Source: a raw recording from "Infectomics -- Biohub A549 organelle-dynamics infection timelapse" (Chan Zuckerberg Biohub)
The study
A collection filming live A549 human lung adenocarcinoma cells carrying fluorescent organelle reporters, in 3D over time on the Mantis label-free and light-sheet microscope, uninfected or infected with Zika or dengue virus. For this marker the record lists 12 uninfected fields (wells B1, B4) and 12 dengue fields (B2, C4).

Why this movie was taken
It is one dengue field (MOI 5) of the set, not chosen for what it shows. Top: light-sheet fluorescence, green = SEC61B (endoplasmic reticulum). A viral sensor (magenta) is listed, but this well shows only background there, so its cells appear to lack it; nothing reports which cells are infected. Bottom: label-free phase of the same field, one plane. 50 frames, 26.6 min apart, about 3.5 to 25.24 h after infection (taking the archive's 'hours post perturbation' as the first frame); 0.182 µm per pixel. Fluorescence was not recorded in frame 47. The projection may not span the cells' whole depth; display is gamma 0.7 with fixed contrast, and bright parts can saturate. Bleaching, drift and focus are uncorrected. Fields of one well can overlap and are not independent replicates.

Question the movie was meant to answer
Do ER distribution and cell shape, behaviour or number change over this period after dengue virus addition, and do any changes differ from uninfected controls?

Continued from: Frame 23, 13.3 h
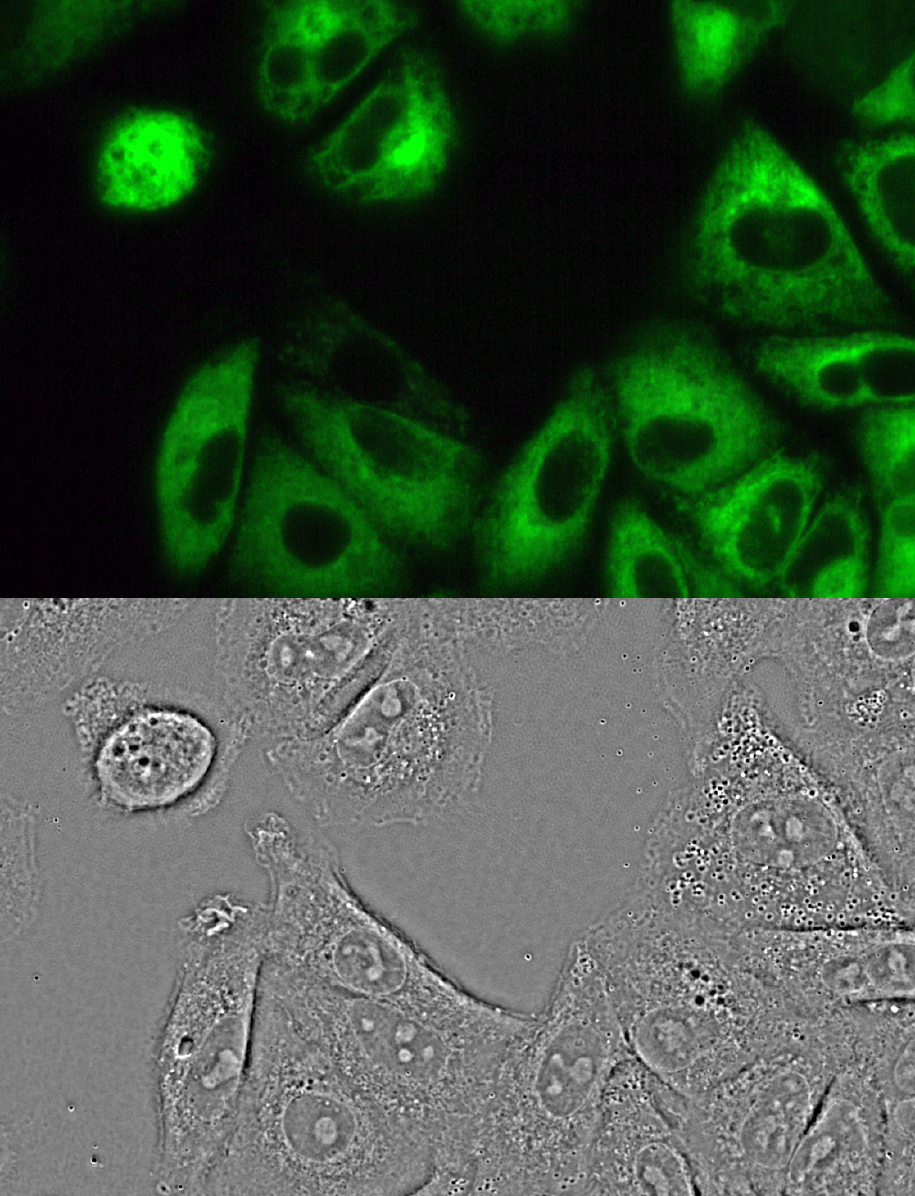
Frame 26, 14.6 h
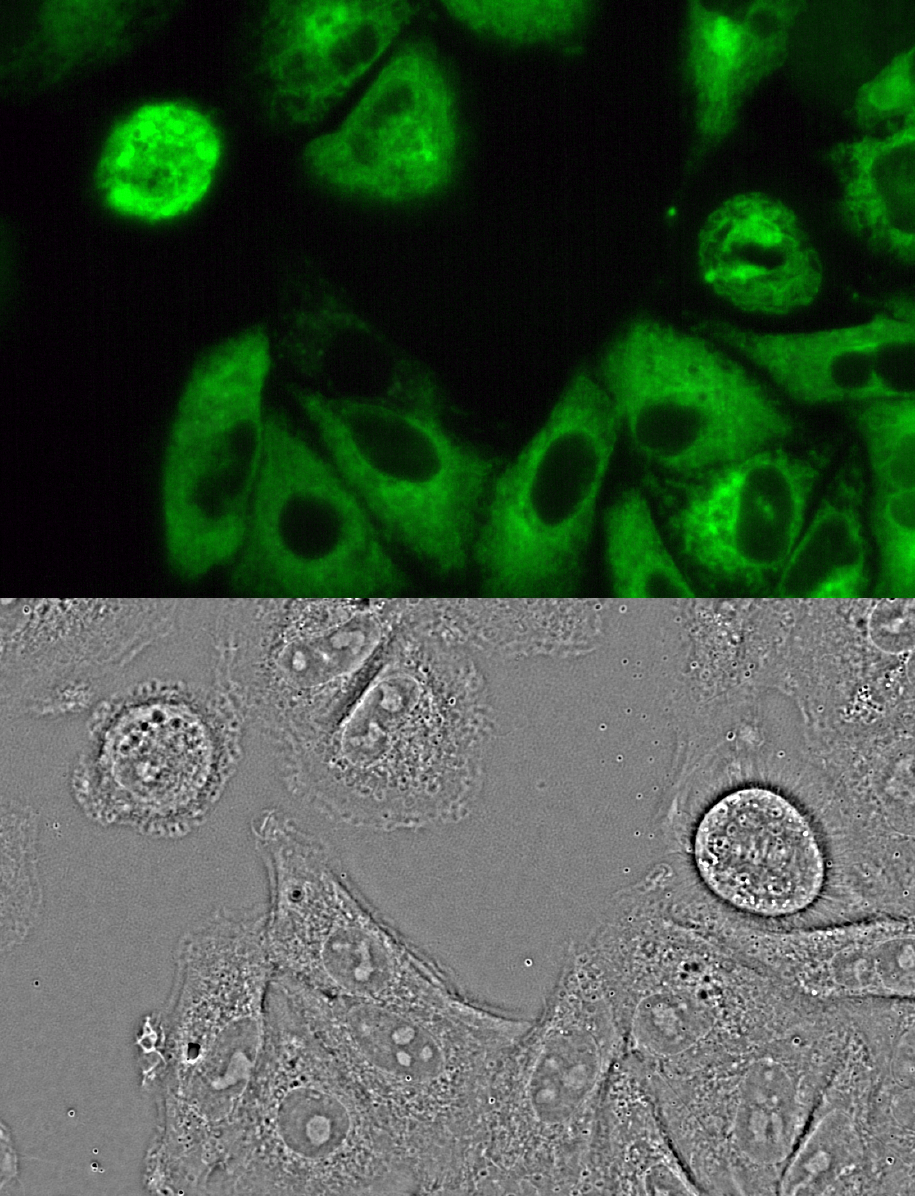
The large wedge-shaped cell enters mitosis, so its earlier compaction may partly have been preparation for division rather than a response to contact. At 13.7 h its nucleus is still bounded but carries faint SEC61B signal. By 14.1 h that signal cuts across an irregular nucleus while the cell is still flat, suggesting envelope folding or early breakdown. By 14.6 h it is a sphere tethered by retraction fibres, with a narrow ER-free bar across its centre, probably chromosomes at a metaphase plate. Dense ER flanks the bar, perhaps around the spindle poles, and curved ER strands line the cortex. Keeping membrane off the chromosomes normally protects their segregation. Its bipolar layout looks orderly, but anaphase has not yet been seen.

The neighbour below extends ER beneath the rounded cell, perhaps using vacated space. In the upper pair, the lower cell's dense ER mass disperses and signal overlies its nucleus, though focus may contribute. The compact bright cell regains an all-round skirt. A second mitosis still does not reveal infection status.

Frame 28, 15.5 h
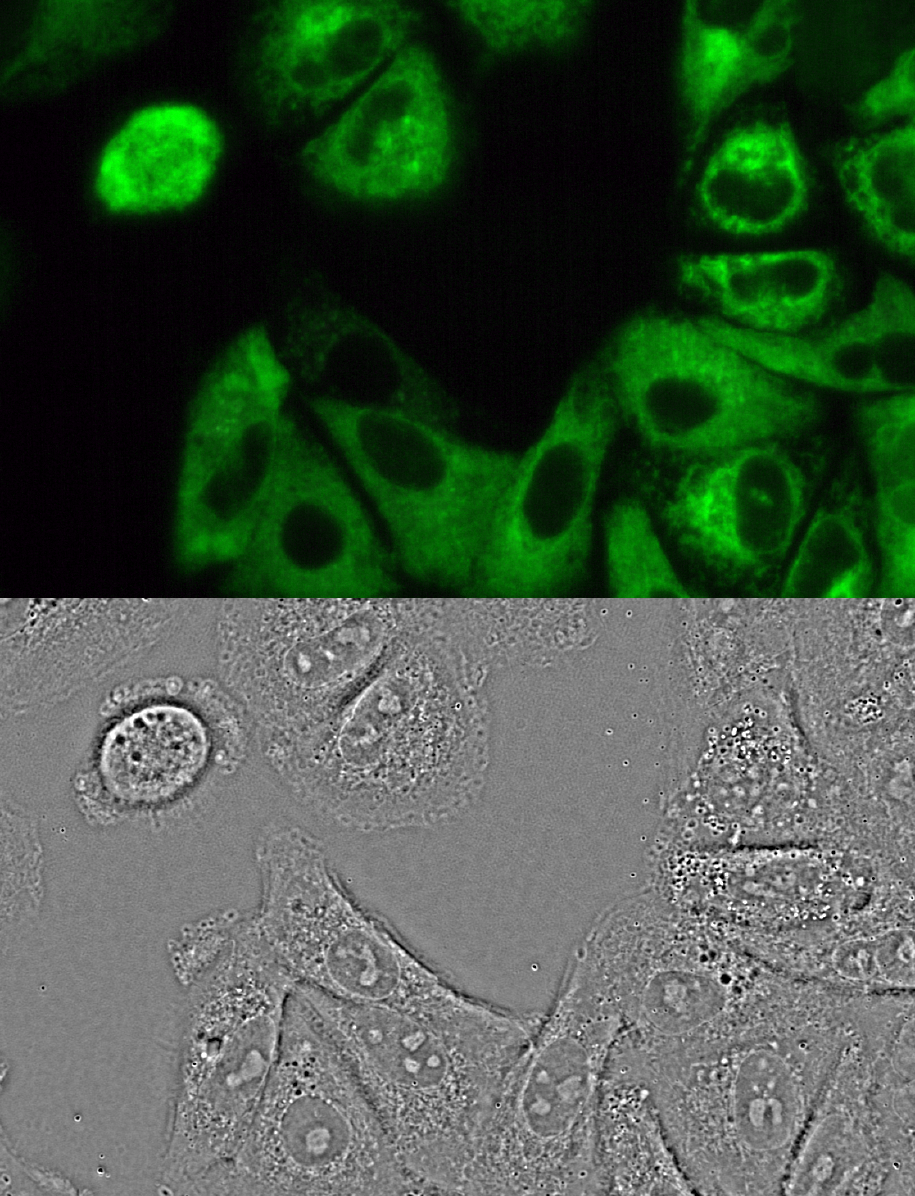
The large cell completes division, resolving the earlier uncertainty about anaphase. By 15.0 h two daughters lie either side of the former plate, so the cut followed the spindle axis the plate implied; each holds a narrow, SEC61B-poor bar, probably still-condensed chromosomes, with ER outside it. By 15.5 h the bars have widened into nuclei with clear SEC61B rims, as ER membrane probably seals around decondensing chromatin. Both nuclei are dented on the side away from the sister, and the upper daughter's densest ER fills its dent. Chromatin probably curved around each spindle pole, leaving ER and centrosome there. Both daughters are already respreading and carry many phase granules, probably inherited vesicles or lipid droplets.

The compact bright cell rounds again by 15.5 h, gaining a sharp phase edge as its skirt breaks into ruffled lobes. Its 8.8 h rounding reversed, so this is not yet evidence of mitosis or death. The lower left cluster's outer cell grows a new flank ruffle.

Orderly envelope reassembly argues against gross ER failure here, but infection status remains unknown.

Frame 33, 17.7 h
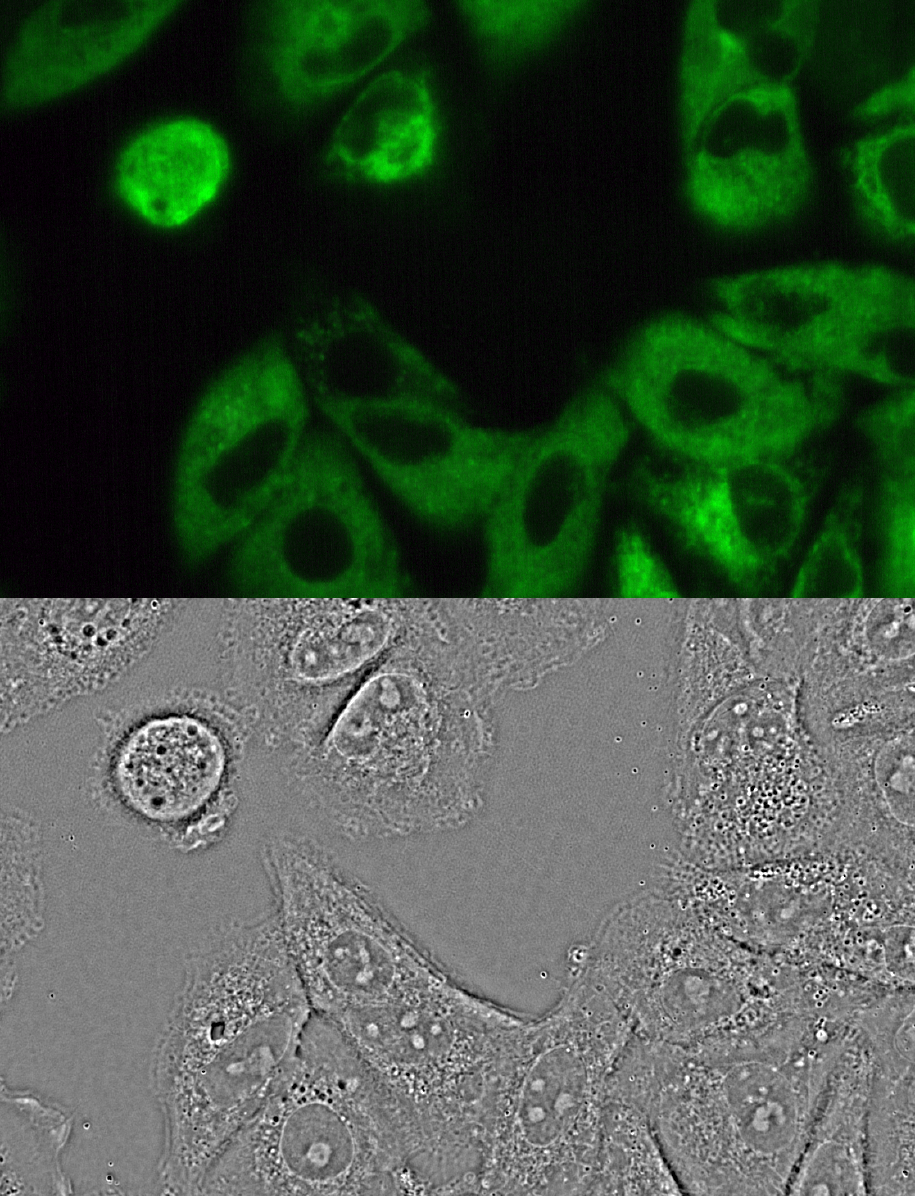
The upper of the two new daughters turns its internal axis around while both respread. Its nuclear dent and the dense ER in it face away from the sister at 15.5 h, swing to the side by 16.4 h and face the sister by 17.3 h, with granules packing in beside them. That they stay together supports a centrosome-Golgi region there, probably turned by microtubule motors. The lower daughter flattens and spreads its bright perinuclear ER evenly, a normal return to interphase.

In the upper pair, the lower cell draws its ER into a dense mass beside the nucleus from 16.4 h, while phase shows its lamella still spread. So the ER withdrew rather than the cell. The streaked daughter holds a similar dense mass, which it has been building since about 13 h, and it now presses one face of the nucleus flat. The cell above it keeps an even ER throughout, so this is a change in particular cells rather than in focus across the field. Dengue could cause such juxtanuclear gathering, but the upper pair's cell has made and dispersed a dense mass before, and an uninfected cell filmed the same way also packs dense ER into its nuclear dent.

The compact bright cell regrows its skirt by 17.3 h, then rounds again without dividing. Nothing here yet identifies infection.

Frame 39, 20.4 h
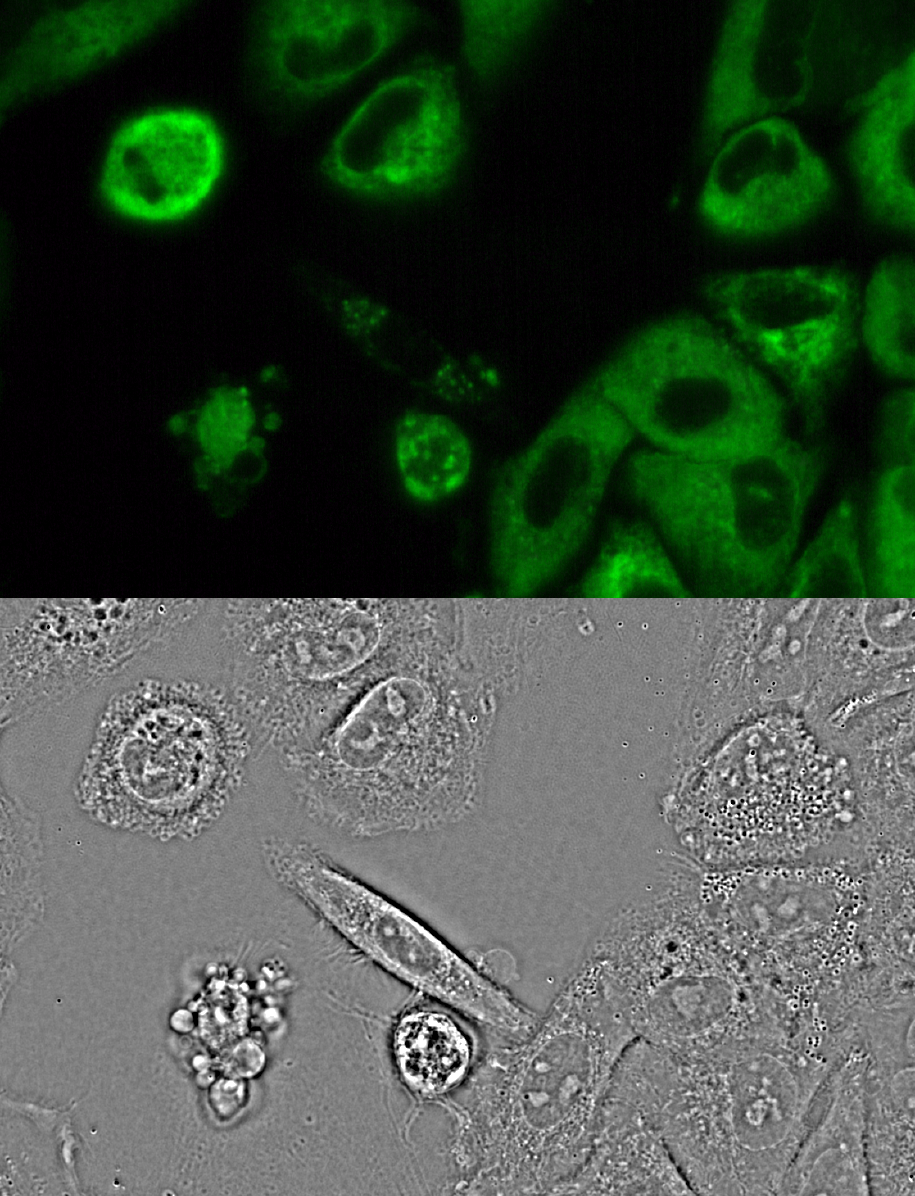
Cell death now breaks up the lower left cluster, the first clear death here. The inner neighbour is flat with ordinary ER at 18.1 h; by 18.6 h it is a contracted, blebbing body shedding fragments. Such speed suggests apoptosis, in which caspase cleavage of ROCK1 drives forceful contraction and blebbing in other work (PMC8087448). By 19.9 h its blebs have given way to a rounded body with clumped ER, held by retraction fibres.

The outer cell gains a few SEC61B puncta by 18.6 h and small ER-free holes from about 19.0 h, then between 19.9 and 20.4 h is replaced by a blebbing remnant; some blebs hold ER, others are nearly empty. The lower cell disappears in the same interval; its fate is unseen, though it may be part of that remnant. The dim-ER cell, losing its neighbours, narrows into a spindle. Three uninfected fields filmed over the same hours show no such spreading death, so a dengue effect is plausible, though shared lineage or local stress could still cluster it.

Elsewhere the ER redistributes quickly in living cells. The streaked daughter's juxtanuclear mass disperses within one interval, between 19.0 and 19.5 h, while the lower daughter of the second division gathers ER beside its nucleus by 20.4 h and the upper pair's mass loosens again. These gatherings are reversible, and the dying cells showed none beforehand.

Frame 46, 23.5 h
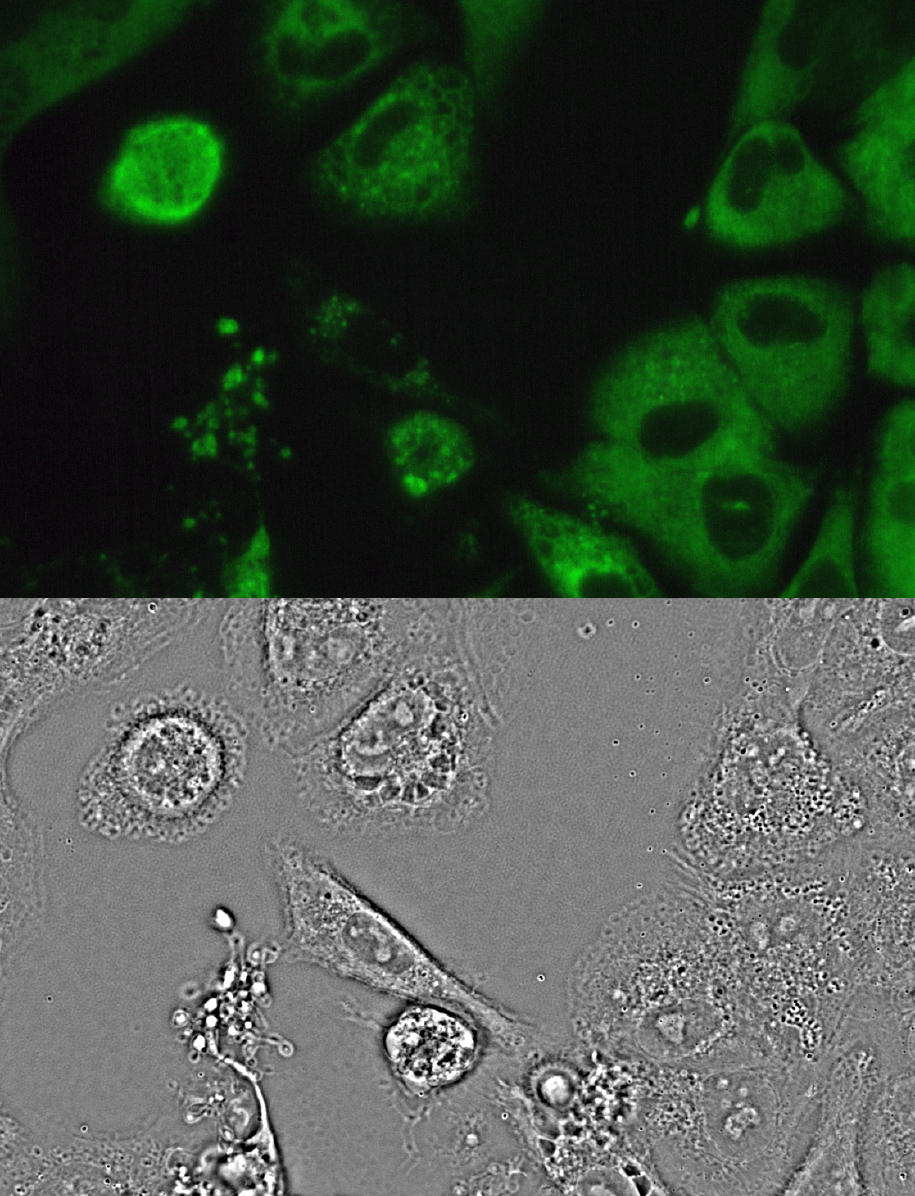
Cell death now reaches the right-hand cluster, while one survivor fills with vacuoles. The cluster's outermost elongated cell has even ER and an intact nuclear rim at 20.4 h; by 20.8 h it is contracted and blebbing, again the speed of apoptosis. By 22.1 h it has shrunk to a clumped body with large, ER-poor blebs. The outer cell's remnant in the lower left separates into beaded fragments carrying SEC61B, probably apoptotic bodies, while the spherical one persists undispersed.

In the upper pair, the lower cell gathers dark-edged vesicles around its nucleus from 21.2 h, and from 22.1 h its ER is squeezed into walls around round holes. These outlast the earlier macropinosome-like holes, suggesting swollen endosomes or dilated ER; Zika causes ER-linked vacuolation in other work. A lower cluster cell, moving into vacated space, also shows holes by 23.0 h.

The dim-ER cell broadens and survives. Spreading death and vacuolation fit dengue stress, but need uninfected controls.

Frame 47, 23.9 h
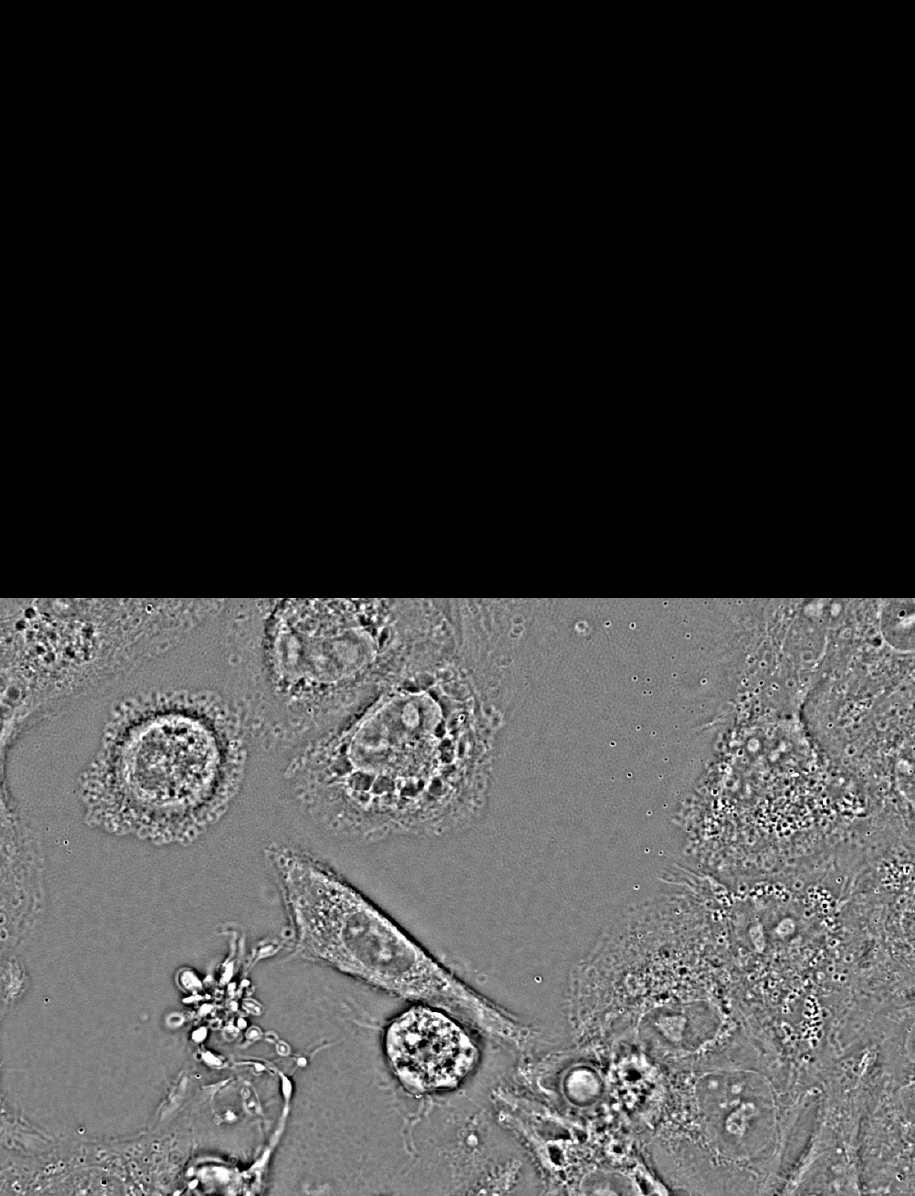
The absence of SEC61B signal at 23.9 h is a missing recording, not ER loss, so only phase shows how the cells fare. The vacuolated cell in the upper pair survives: dark-edged vacuoles still crowd around its nucleus, nucleoli remain visible and its lamella stays spread. That persistence again favours swollen compartments over brief macropinosomes, but cannot show whether they are endosomal or ER-derived. Its upper neighbour also has more conspicuous perinuclear granules, though focus may contribute.

The lower left remnant's beaded fragments draw into a tighter rosette, still joined by a stalk, probably as its membrane tethers retract. The spherical dead cell keeps its coarse contents and has not dispersed. Beside the right-hand cluster, granular material condenses next to a round, smooth body, perhaps debris and a swollen bleb from the earlier death.

The dim-ER cell remains spread, the compact bright cell keeps its skirt, and most of the right-hand cluster stays flat. No new cell clearly begins dying, so damage remains uneven and its link to dengue unproven.

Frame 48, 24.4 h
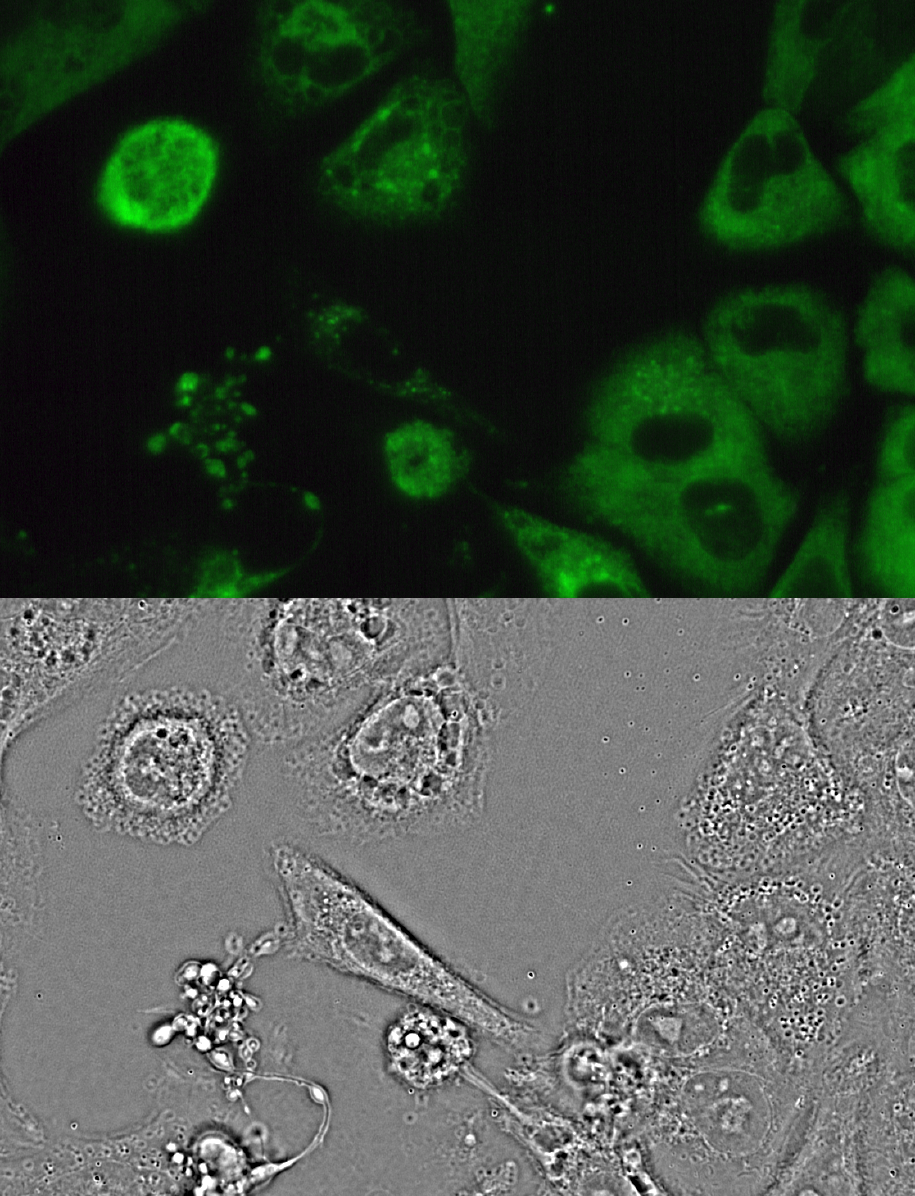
The returning SEC61B signal shows that vacuolated cells keep a continuous ER, which supports the reading of 23.9 h as a recording gap. In the upper pair, ER forms thin walls around round holes in both cells, so vacuolation is not confined to the lower one; that cell also has bright SEC61B patches, probably ER compressed between vacuoles. Because SEC61B labels membrane, the empty holes could still be endosomes or dilated ER.

The dead remnants keep condensing. The lower left rosette tightens into refractile beads that still carry SEC61B, and the spherical cell shrinks around coarser contents, its ER left as a ring around a dark centre. Near the stalk's lower end, a body rounds up with blebs; it could be another dying cell or the lower half of the earlier remnant, and its origin is unclear.

Most right-hand cells stay flat with even ER, despite lobed nuclei. The nucleus carrying a bright streak is that of the larger daughter from 9.3 h, so the streak has lasted about 14 hours, which favours a stable envelope fold over passing ER. In the cell above it, SEC61B gathers into small bright puncta beside the nucleus. Damage remains patchy.

